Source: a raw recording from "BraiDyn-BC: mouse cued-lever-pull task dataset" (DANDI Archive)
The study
25 water-restricted, head-fixed mice learned over 15 sessions to pull a lever with the right forelimb within 1 s of a tone and hold it for water, while the dorsal cortex was imaged. The collection was made to relate cortex-wide activity to movement and to behavioural change during learning.

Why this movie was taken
It is one excerpt of many, not chosen for its content: female VG1-GC#54 (VGluT1-Cre::Ai162), awake, day 9. GCaMP6s in excitatory neurons reports population calcium through intact skull, not single cells. Left panel: blue-excited fluorescence, fixed contrast. Right panel: blue minus violet dF/F against each pixel's 25th percentile in the clip, -4.5% (black) to +19.8% (white); some vessel signal may remain. Olfactory bulbs top, visual cortex bottom, left hemisphere left. 199 frames, 0-59.4 s, about 0.3 s each (9 raw frames averaged), so faster events blur; no spatial scale. Tones: 3.8, 11.3, 28.9 s (successful pulls), 18.4, 36.1 s (missed). Water: 4.3, 11.6, 29.3 s. Lever pulled: 4.0-5.8, 11.4-12.6, 23.5-24.0, 29.1-29.3, 41.7-42.0, 44.7, 47.1-48.0, 51.8, 55.3, 58.0 s. Main licking: 4.2-9.8, 11.5-18.8, 29.2-33.0, 36.3-40.0 s.

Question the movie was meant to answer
Where and when does cortical activity change, if at all, around tones, pulls, water, licking and other movement?

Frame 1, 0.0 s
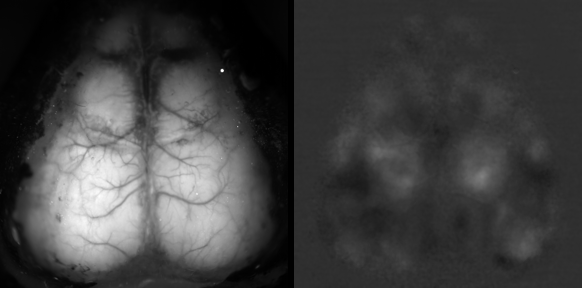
The dorsal cortex of an awake mouse is seen here through intact skull: frontal motor areas behind the olfactory bulbs, limb and whisker somatosensory cortex further back, and visual and retrosplenial cortex posteriorly. Excitatory neurons carry GCaMP6s, which brightens when spiking and synaptic input raise calcium. Each patch sums many cell bodies, dendrites and axons, and the sensor's slow decay outlasts the spikes. In the task, a tone should engage auditory pathways, motor cortex should help drive the right forelimb, mainly from the left hemisphere, and touch, proprioception, licking and water should feed back to sensorimotor areas. By day 9 the mouse has had practice, so the coming trials test how cue, action and reward recruit these areas, and whether a missed tone differs from a rewarded one.

The cortex is already active 3.8 s before the first tone. Paired central-parietal patches, probably limb somatosensory cortex, sit moderately above their baseline, with the strongest focus on the right and a broader, ring-like patch on the left. A weaker focus lies in right posterolateral cortex, while neighbouring lateral areas are at or below baseline. This bilateral pattern could reflect posture, small limb movements or spontaneous activity; without body video, one frame cannot separate them.

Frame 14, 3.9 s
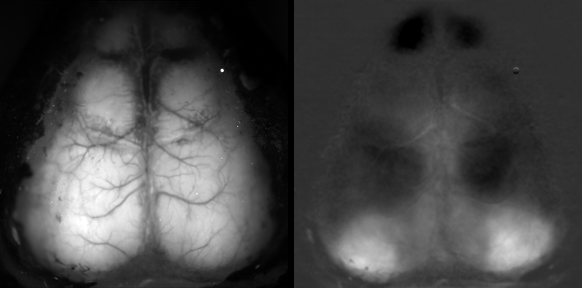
Cortical activity shifts from limb somatosensory to visual areas before the tone sounds. The paired central-parietal patches dim, return at 1.2 s, then fade by 1.8 s and fall below baseline by 2.7 s. Left posterior cortex dips at 1.8 s, then visual cortex rises, the right from 2.4 s and the left by 2.7 s, and both strengthen and spread through 3.9 s. Because this rise leads the 3.8 s tone by more than a second, the cue cannot have caused it. A visual input or a change in arousal or attention could drive it. The somatosensory decline fits reduced limb movement, since the load sensor records only about a fifth of the session-average body movement between 2 and 4 s.

Midline retrosplenial cortex climbs from about 2.7 s, so it too starts before the tone. Medial frontal cortex rises mainly at 3.9 s, where a small tone or early-pull contribution is possible. No left-dominant forelimb motor response is evident yet. The olfactory bulbs fall well below baseline from 2.7 s, perhaps through altered sniffing or blood volume; faint vessel-shaped lines show that vascular or motion signal remains.

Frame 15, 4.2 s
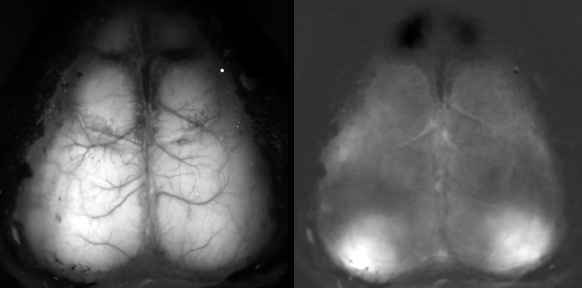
The dorsal cortex switches from a mainly visual pattern to broad activation as the mouse begins its pull at 4.0 s. In one 0.3 s step, frontal motor and central somatosensory areas rise together in both hemispheres, and the below-baseline parietal patches largely fill in, leaving a weak remnant on the right. The strongest new focus lies at the left anterolateral edge, probably lateral forelimb or mouth somatosensory cortex, with a fainter rise on the right. Left dominance fits the right-forelimb pull, but licking starts at 4.2 s and could contribute, as could the tone. Water arrives at 4.3 s, probably inside this averaged frame, so timing alone cannot exclude reward, although cue, pull and licking all begin first.

The widespread component probably combines arousal with movement feedback; recorded body movement rises from 0.2 to 1.8 times the session average across the 4 s mark. Visual cortex stays high, the left slightly brighter, continuing its pre-tone rise. Midline vessels also sharpen, so some of the midline increase may be blood-volume or motion residue.

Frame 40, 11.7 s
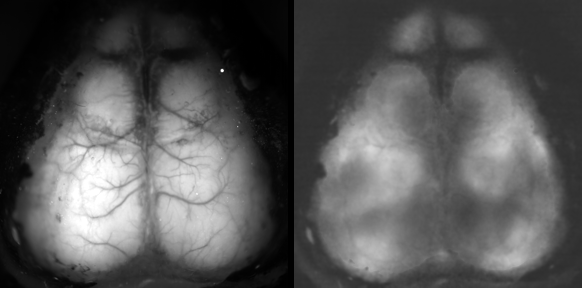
The cortex moves from a visual-dominated state to bilateral sensorimotor activity that outlasts the first pull, then begins a second visual rise before the next tone and a second sensorimotor surge after it. By 5.4 s, visual cortex has dimmed while lateral frontal, probable mouth and limb somatosensory areas have brightened; visual activity is largely gone by 6.6-7.8 s. The sensorimotor pattern fades but persists through 9.3 s, well past lever release at 5.8 s, so sensor decay alone is unlikely to explain it. Licking until 9.8 s could sustain mouth and lateral motor activity; the limb patches probably also reflect posture or paw movement, since recorded body movement stays above the session average.

By 10.5 s, left limb and both visual cortices have risen, and visual cortex peaks near 11.1 s, before the 11.3 s tone. A short burst of lick contacts at 10.5-10.7 s accompanies this rise, so movement, arousal or anticipation could drive it. By 11.7 s, limb and anterolateral areas jump on both sides, after the tone, pull, lick onset and water within 0.4 s, while visual cortex has already reached its level. The left limb patch is broader, fitting a right-forelimb pull, but that asymmetry preceded it. Cue and reward contributions cannot be separated here.

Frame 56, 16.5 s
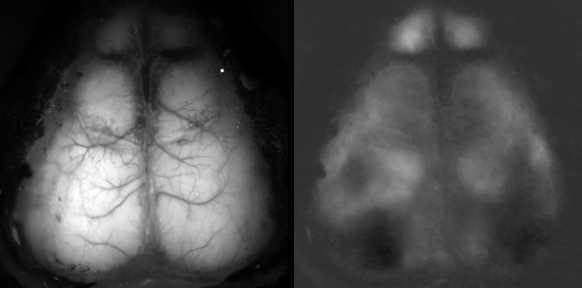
The cortex reaches a broad sensorimotor peak late in the second pull, then settles into a narrower pattern while licking continues. From 12.0 to 12.9 s, as the lever is held and then released about a second after water, frontal motor, limb somatosensory and probable mouth areas are high in both hemispheres. The right frontolateral cortex is at least as active as the left, so right-forelimb drive alone cannot explain the peak; licking, posture and reward-related arousal probably add to it. Sharpened midline vessels leave some vascular or motion residue.

Lateral frontal activity roughly halves by 14.1 s, then holds through 15.9 s together with both lateral edges, while medial frontal cortex falls nearly to baseline. Continued licking could sustain the lateral part. The limb patches dip as well, then brighten again near 15.0 s, left stronger. Over two seconds after release, this rebound cannot be lingering sensor signal; paw or postural movement is likelier, and recorded body movement is still above average.

Visual cortex diverges: the left fades as a right focus peaks at 12.6 s, perhaps from one-sided visual input or spontaneous activity. Part of the left drops below baseline by 15.6 s, and lateral parts of both by 16.5 s. The olfactory bulbs brighten meanwhile, possibly through sniffing or blood-volume change.

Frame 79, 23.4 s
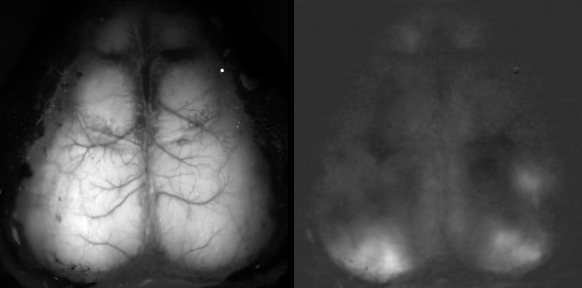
The cortex lets the missed tone pass without the broad frontal and sensorimotor surge seen early in the first pull, then swings from limb to visual activity. Left visual cortex has already been climbing since 16.8 s, so its small peak around 18.6 s was not started by the 18.4 s tone, and it falls below baseline by 19.5 s. Limb, retrosplenial and right lateral-edge cortex add only 2-3% in the first half second after the tone. That contrast suggests movement and arousal, more than sound alone, drove the earlier surge, although averaging could hide a brief auditory response.

Limb somatosensory patches strengthen as the licking bout ends at 18.8 s, left first, and peak near 20.7 s on both sides. Only one isolated lick contact, at 20.0 s, falls in this period and recorded body movement is about half the session average, so a small paw or postural adjustment is more likely. They collapse by 22.2 s as the right visual cortex brightens, with the left following strongly by 23.4 s. A right lateral focus, possibly whisker cortex, grows alongside. Frontal motor cortex is still near baseline at 23.4 s, around the onset of the 23.5 s pull. With no tone for five seconds and little body movement, this recurring visual state probably reflects quiet waiting, arousal or visual input. The olfactory bulbs fade too.

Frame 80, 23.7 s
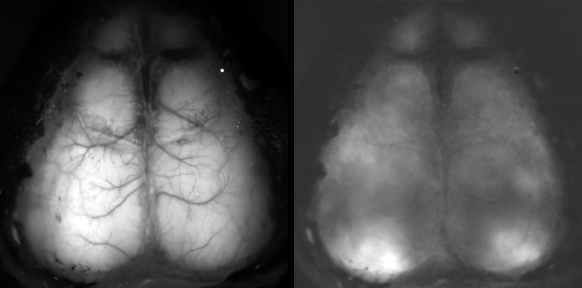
The cortex switches within one 0.3 s step from a mainly visual state to broad sensorimotor activation as the mouse makes an uncued pull at 23.5 s and begins licking at 23.6 s. Frontal motor and central somatosensory areas rise in both hemispheres, and the low right parietal patch fills in. The left lateral frontal-somatosensory region gains most, as expected if the right forelimb's motor drive and touch or proprioceptive feedback engage the opposite hemisphere.

This closely resembles the first pull's onset, but with no tone for five seconds and no water. Cue and reward delivery are therefore not needed for the surge. Licking remains a strong candidate for part of it, especially in lateral frontal and mouth cortex, because the lick sensor is active from 23.6 s; pull and lick drive cannot be separated this closely in time.

Both visual cortices, already high, strengthen further, the left more. Arousal accompanying movement probably adds to the widespread rise. The olfactory bulbs brighten slightly too, so sniffing or residual blood-volume or motion signal may contribute, while retrosplenial cortex changes little.

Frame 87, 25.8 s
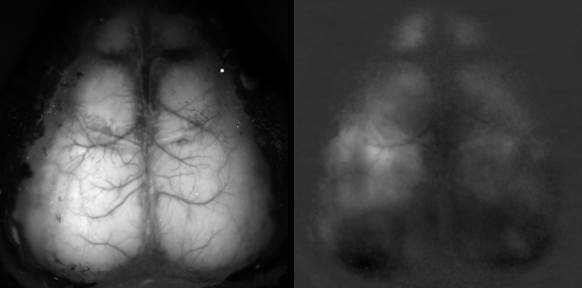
The cortex completes the uncued pull with a left-dominant sensorimotor surge that peaks after the lever is released, then shrinks to a left limb remnant. Left forelimb somatosensory and lateral frontal cortex climb through 24.0-24.3 s and peak near 24.6 s, about 0.6 s after release and just as a short lick bout (23.6-24.6 s) ends. The left bias is strong in forelimb cortex (about 20% against 12%), but lateral frontal cortex rises almost equally on the two sides and the lateral edges nearly so. A right-forelimb pull fits the one-sided forelimb part, while licking, a midline act controlled by orofacial cortex, fits the bilateral frontal and lateral-edge part better. GCaMP6s lag, touch and proprioceptive feedback, and paw repositioning could also delay the peak.

Frontal and lateral-edge activity fades by 25.5-25.8 s, sooner than after the first rewarded pull, as expected if licking sustains it, because this bout lasted one second rather than more than five. Visual cortex falls first, from 24.3 s, and ends below baseline, most deeply on the left. Delayed blood-volume change may deepen that trough, since midline vessels brightened briefly at 24.0-24.3 s. The olfactory bulbs stay raised, possibly through sniffing.

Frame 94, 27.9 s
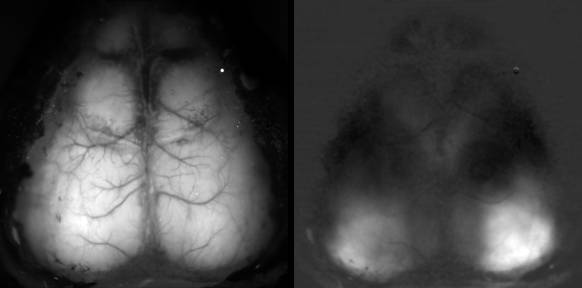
The cortex lets the last of the pull response die away, then switches abruptly back to the visual-dominated state. The left limb remnant shrinks through 26.4 s and is nearly gone by 27.0 s. It halves about every 0.6-1.0 s, close to the half-decay reported for GCaMP6s in mouse motor cortex (0.65 ± 0.35 s, PMC4177405), so the sensor's own decay could account for most of this tail without continued paw movement. Recorded body movement is low, a fifth of the session average. The olfactory bulbs fade over the same period.

Visual cortex stays mostly low until 27.6 s, but its troughs alternate between hemispheres within a few tenths of a second. Those shifts are fast for blood volume, so the delayed vascular dip suggested earlier cannot be the whole explanation.

By 27.9 s both visual cortices jump together, the right most strongly (to about 19%), while lateral frontal and limb areas stay low. This comes a second before the 28.9 s tone and so cannot be evoked by it. Similar rises preceded two other tones, but also the uncued pull, so anticipation is not established; shared visual input or an arousal shift in a quiet animal remains plausible.

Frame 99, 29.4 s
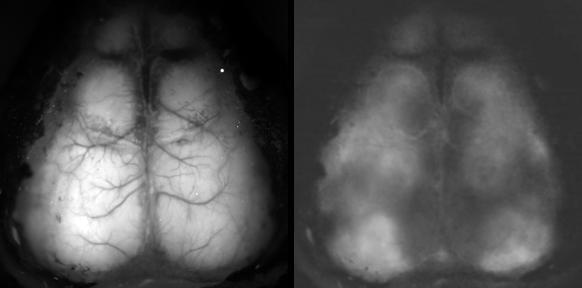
The cortex lets its visual state collapse around the tone, then shifts into sensorimotor activity as the mouse makes its rewarded pull. Right visual cortex peaks at 27.9 s and the left at 28.2 s, when midline retrosplenial and medial frontal areas are also raised and limb somatosensory cortex is at its lowest. The limb troughs are already filling at 28.5 s, left first, before the 28.9 s tone, and by 28.8 s the visual signal has weakened. This shift therefore begins before both the cue and the 29.1 s pull, and could reflect preparation or small paw movements.

A small left limb focus stands out at 29.1 s, around pull onset, and by 29.4 s lateral frontal and limb areas have risen on both sides, the left more in limb cortex. Left bias again fits right-forelimb drive and feedback; licking and water, at 29.2-29.3 s, may add to the bilateral part. Left visual cortex rebounds from 28.8 to 29.4 s while the right dips and then recovers. A similar rise accompanied the uncued pull, so it is not tone-specific. Brightened vessels mean some vascular or motion signal remains.

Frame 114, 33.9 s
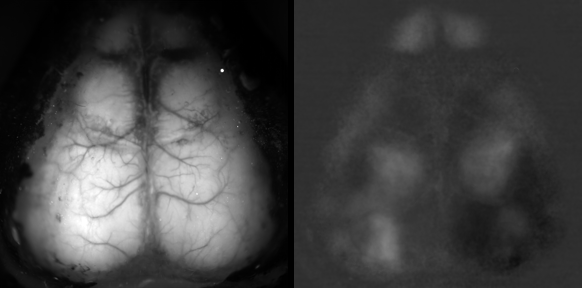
The cortex runs through two sensorimotor phases after this brief rewarded pull. At 29.7-30.0 s, lateral frontal and probable mouth areas are high on both sides as visual cortex dims. Both ease by 30.9 s but stay raised until licking ends at 33.0 s, and are nearly gone by 33.9 s. That course follows the licking bout closely and supports orofacial motor drive or feedback in both areas.

The limb patches instead weaken by 30.9 s, then surge again, the right already broad at 31.8 s and the left strongest near 32.4 s. Three seconds after lever release, this cannot be lingering sensor signal from the pull; paw or postural movement during licking is more likely, and the load sensor records above-average body movement from 30 to 34 s. Both patches are fading by 33.9 s.

Visual cortex drops below baseline by 31.8 s, and its hemispheres then diverge: the left is deepest at 32.4 s while a small right focus appears, yet by 33.9 s a left medial focus rises as right posterior cortex sinks. The olfactory bulbs stay raised past the last lick, so licking alone does not sustain them.

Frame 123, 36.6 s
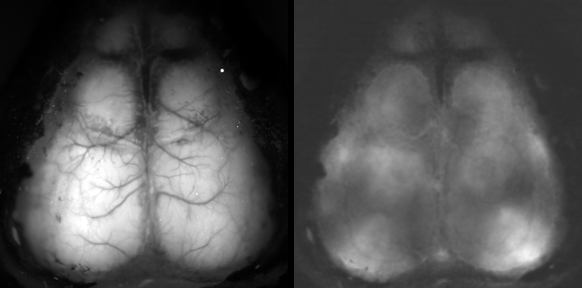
The cortex passes through its visual state into a broad surge around the missed tone, without a recorded pull or water. The limb patches fade by 34.8 s; by 35.4 s both visual cortices have risen modestly, while lateral frontal and somatosensory areas sink far below baseline, sparing the midline. Recorded body movement drops to a tenth of the session average between 34 and 36 s, so this probably reflects reduced sensorimotor drive in a still, waiting mouse. The left visual signal then weakens while the right persists, and the deep troughs are already filling at 36.0 s, around the 36.1 s tone.

By 36.6 s, frontal, limb, lateral-edge and visual areas are all raised, 0.3 s after licking begins. A completed pull is therefore not needed for this surge; lick initiation, arousal, the tone or a paw movement too small to register could drive it. The left limb is stronger again, so that bias alone cannot identify a pull. Unlike the first missed tone, which came during ongoing licking, this one precedes a new bout, favouring movement onset over sound alone. Sharpened vessels suggest some vascular or motion signal.

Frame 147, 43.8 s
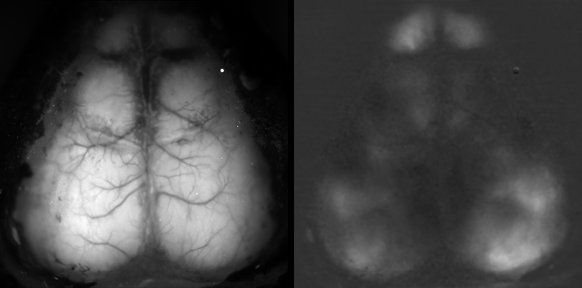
The cortex runs through a full licking-phase sensorimotor pattern without water, enters a second limb-centred phase around an uncued pull, then returns to its visual state. By 37.8 s lateral frontal, probable mouth and limb areas are strong on both sides, the left limb most, while visual cortex dims. This resembles the pattern after rewarded pulls, so water is not required; licking and accompanying paw or postural movement are likelier drives. Frontal activity fades from 40.2 to 41.4 s once licking ends, whereas the limb patches persist.

At 41.4 s, before the 41.7 s pull, activity already extends from the left limb into a posterolateral band, possibly whisker cortex, with small medial visual foci on both sides. By 42.3-42.6 s, just after release, forelimb and posterolateral areas peak on both sides, so whisking or body movement probably adds to forelimb feedback. This pull comes without any lick contact, and lateral frontal cortex stays below 5% throughout. Forelimb and whisker cortex can therefore be recruited without the frontal surge, which supports licking as a main source of the frontal part in the earlier pulls.

By 43.8 s sensorimotor activity has collapsed and right visual and lateral cortex dominate, as before the 23.5 s pull. The olfactory bulbs brighten after licking ends, peaking near 42.9 s, so licking does not drive them directly.

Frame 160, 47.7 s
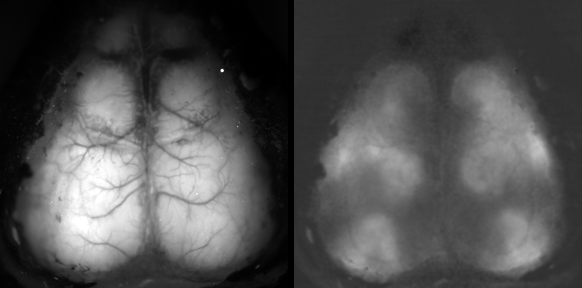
The cortex barely responds to one brief uncued pull, falls quiet, then surges during a longer one accompanied by licking. Right visual activity collapses by 44.4 s, leaving a probable whisker focus. At 45.0 s, 0.3 s after the 44.7 s pull, forelimb, lateral and left posterior areas rise only slightly and lateral frontal cortex stays below baseline. A lever pull alone is therefore not enough for the broad surge. This pull has no lick contact and falls in a period of low body movement, so accompanying licking or body movement, effort and duration are the likely differences, although averaging would dilute a very brief peak.

By 46.5 s limb and right visual areas are low, and at 47.1 s, as the longer pull begins, they have only started to recover. Licking starts at 47.2 s, and by 47.7 s frontal, limb, lateral-edge and visual areas are high on both sides. The left limb is stronger, but right frontal cortex exceeds the left, as expected if licking, posture or arousal adds bilateral drive to the right-forelimb pull. Visual cortex joins from a low state, so an immediately preceding visual phase is not required. The olfactory bulbs are climbing from a trough at 47.1 s but are still just below baseline, so they lag the surge.

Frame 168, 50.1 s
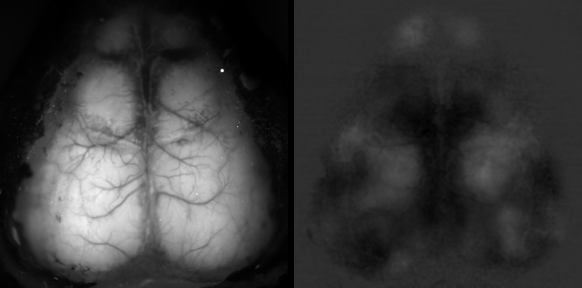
The cortex carries the longer uncued pull to a strong bilateral peak after lever release, then collapses through baseline in about 1.5 s. Frontal, limb and lateral-edge areas are still climbing at release (48.0 s) and are strongest at 48.3-48.6 s, a lag like that of the 23.5 s pull and again just after a one-second lick bout (47.2-48.1 s). Forelimb and lateral-edge cortex are nearly equal on the two sides and lateral frontal cortex is stronger on the right, so right-forelimb feedback cannot explain the whole pattern. Without water, licking probably accounts for much of the frontal and lateral-edge part, with bilateral paw or postural movement in the limb patches; recorded body movement is above average.

Frontal and lateral-edge activity fades first, while the limb patches, now slightly stronger on the right, remain weakly visible at 50.1 s. Left visual cortex dims during the peak and recovers a little before ending below baseline, whereas the right rises again to about 11% near 48.9 s and then falls. Medial frontal and midline areas sink too; vessels that were brightest at 48.3 s darken by 49.2 s, so blood-volume change may deepen this fall.

The olfactory bulbs rise by 48.6 s and stay raised through 49.8 s, joining the surge late, perhaps through sniffing or blood volume.

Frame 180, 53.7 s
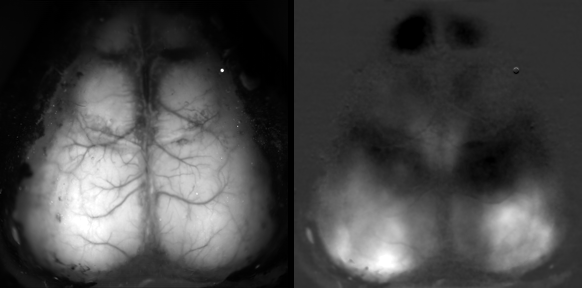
The cortex falls quiet, barely responds to another brief uncued pull, then jumps into its visual state. By 50.7 s the limb patches are nearly gone and both visual cortices sit in deep troughs, while body movement is a tenth of the session average. Stillness alone therefore does not produce the visual state. At 51.9 s, just after the 51.8 s pull, activity is raised mainly in paired retrosplenial bands and a small pair of midline foci farther forward. These had begun rising by 51.3 s, so the pull did not start them; a change in arousal or internal state may have. Lateral frontal cortex shows no surge, as with the 44.7 s pull. Neither pull came with a lick contact, supporting the idea that licking or accompanying body movement matters more than lever displacement alone.

A small left limb focus at 52.5 s, lingering at 53.1 s against darker surroundings, could be limb feedback or repositioning; its medial position suits hindlimb at least as well as forelimb. Between 53.4 and 53.7 s, in a single step, both visual cortices jump from below baseline to high signal (about 14% left, 9% right) with retrosplenial and posterolateral cortex, too quickly for blood volume to be the likely main cause, while limb areas stay low. No tone, pull or lick coincides, so visual input or an arousal shift remains likeliest. The olfactory bulbs, low since 51.3 s, recover briefly at 52.2 s and sink again.

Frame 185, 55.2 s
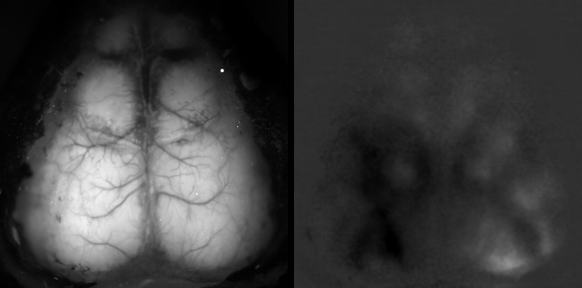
The cortex passes activity from visual areas to medial frontal cortex, then drops into a low, asymmetric state just before the 55.3 s pull. By 54.0 s both visual cortices have dimmed while medial frontal, retrosplenial and lateral posterior areas rise on both sides, encircling limb patches that are still low, the right deeper. Medial frontal activity is strongest around 54.0-54.3 s and fades by 54.9 s. No tone, pull or main licking coincides, and limb cortex is not recruited, so this differs from the pull-related surges. It probably reflects an internal arousal or attention shift, perhaps carried by known visual-retrosplenial-frontal connections, though order alone cannot prove propagation.

The limb troughs fill by 54.6 s, leaving a small left focus, then a weaker right one, possibly from paw adjustment. Left visual and surrounding parietal cortex sink below baseline by 55.2 s, whereas right visual and probable whisker foci persist. Frontal cortex is near baseline, so no strong preparatory surge is evident. The olfactory bulbs recover to baseline by 54.6 s.

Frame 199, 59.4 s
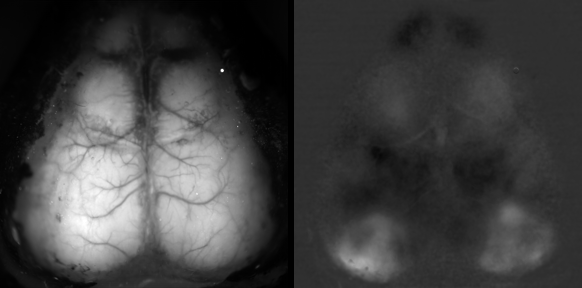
The cortex passes through two more brief uncued pulls without a full sensorimotor surge and ends in a partly visual state. By 55.8 s, half a second after the 55.3 s pull, visual cortex jumps on both sides, the right more strongly, while frontal cortex rises only modestly and left limb cortex stays low. By 56.7 s left limb and parietal cortex sink far below baseline. A small right limb focus, clearest at 56.4 s, outlasts this fall; a right-forelimb pull does not readily explain it, and postural or left-paw input is possible.

These troughs are already filling at 57.9 s, around the 58.0 s pull. The limb patches then rise briefly above baseline at 58.2 s, by only 2-3% and on both sides, and are back at or below it by 58.8 s as lateral areas sink again. All four brief, unrewarded pulls since 44.7 s thus evoked little. None came with a lick contact, supporting accompanying licking or body movement, effort or duration as the likelier drive, though averaging would dilute short peaks.

By 59.4 s left visual cortex jumps back to about 7% beside a right visual cortex that has stayed moderately raised, while the limb patches remain slightly below baseline. With no tone since 36.1 s and little recorded body movement, this recurring state probably reflects arousal or visual input.

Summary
The dorsal cortex of this mouse moves between two main population states. In the visual state, both visual cortices are active while limb somatosensory cortex is low or near baseline (2.7-3.9, 23.4, 27.9-28.2, 53.7 s; weaker at 35.4 and 59.4 s). It appeared mostly when recorded body movement was low. In the sensorimotor state, lateral frontal, limb somatosensory and probable mouth areas activate on both sides, with forelimb cortex often left-biased, probably combining motor drive, touch and proprioceptive feedback, and arousal. This state appeared at the onset of all six main lick bouts: with the rewarded pulls (4.2, 11.7-12.6, 29.4-30.0 s), the uncued pulls at 23.5 and 47.1 s, and unrewarded licking around the missed tone (36.6-37.8 s). The five pulls without lick contacts gave no lateral frontal surge: the 41.7 s pull engaged forelimb and probable whisker cortex, and four brief ones from 44.7 s on evoked little. Visual cortex often joined at onset, then dimmed. Frontal and lateral-edge activity tended to follow licking, while limb patches persisted or surged again (15.0, 20.7, 32.4 s), probably through paw or postural movement. Around 54 s, activity passed from visual to retrosplenial and medial frontal cortex without limb cortex, probably reflecting an internal shift.

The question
The movie answers partly. It clearly shows broad sensorimotor activation around lick onset, with or without a pull, cue or reward; the 29.4, 36.6 and 47.7 s frames show this. Limb activity without a pull (0.0, 20.7 s) suggests other movement. Tone effects are unresolved: the 18.4 s missed tone was followed by only small changes, its left visual rise having begun before it, whereas the 36.1 s one coincided with new licking. Water effects cannot be separated from pulling and licking, but similar patterns without water show that reward delivery is not required. Few trials, 0.3 s averaging, slow GCaMP6s, residual vessel signal and no body video limit causal claims.

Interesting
1. The visual state recurs without tones, usually in a quiet mouse with limb cortex low, as at 27.9 and 53.7 s. The two areas do not simply oppose each other: they rise together at movement onset and correlate weakly positively over the clip (r about 0.4). Quiet waiting, an arousal shift or visual input could explain the state, but stillness is not sufficient, since visual cortex was deeply low at 50.7 s with almost no body movement. I am confident of the recurrence, not the cause. Pupil, eye and body video, with sessions in darkness, would test it.

2. Lateral frontal and mouth cortex surged with licking rather than with lever pulls as such. Duration alone is a poor explanation, because the 0.2 s rewarded pull at 29.1 s gave a full surge and the 0.3 s lick-free pull at 41.7 s did not. In this mouse's day-14 clip lateral frontal cortex also stayed low away from licking, but in another, resting mouse it rose with some lick-free pulls, so the link is not exclusive. Neurons in mouse anterolateral motor cortex respond to both licking and forelimb pulls (PMC10255067). Confidence is moderate, since licking coincides with pulling, body movement and engagement. Full-rate imaging with tongue and paw tracking, comparing matched pulls with and without the spout, would separate these.

3. The olfactory bulbs fluctuate slowly, bright at 16.5 and 42.9 s and well below baseline at 3.9 and 53.7 s, and outlast licking. Sniffing-related input or blood volume could explain this. The change is clear, but its neural origin is uncertain. Respiration recording, and the same imaging in mice expressing a calcium-insensitive fluorophore, would help.

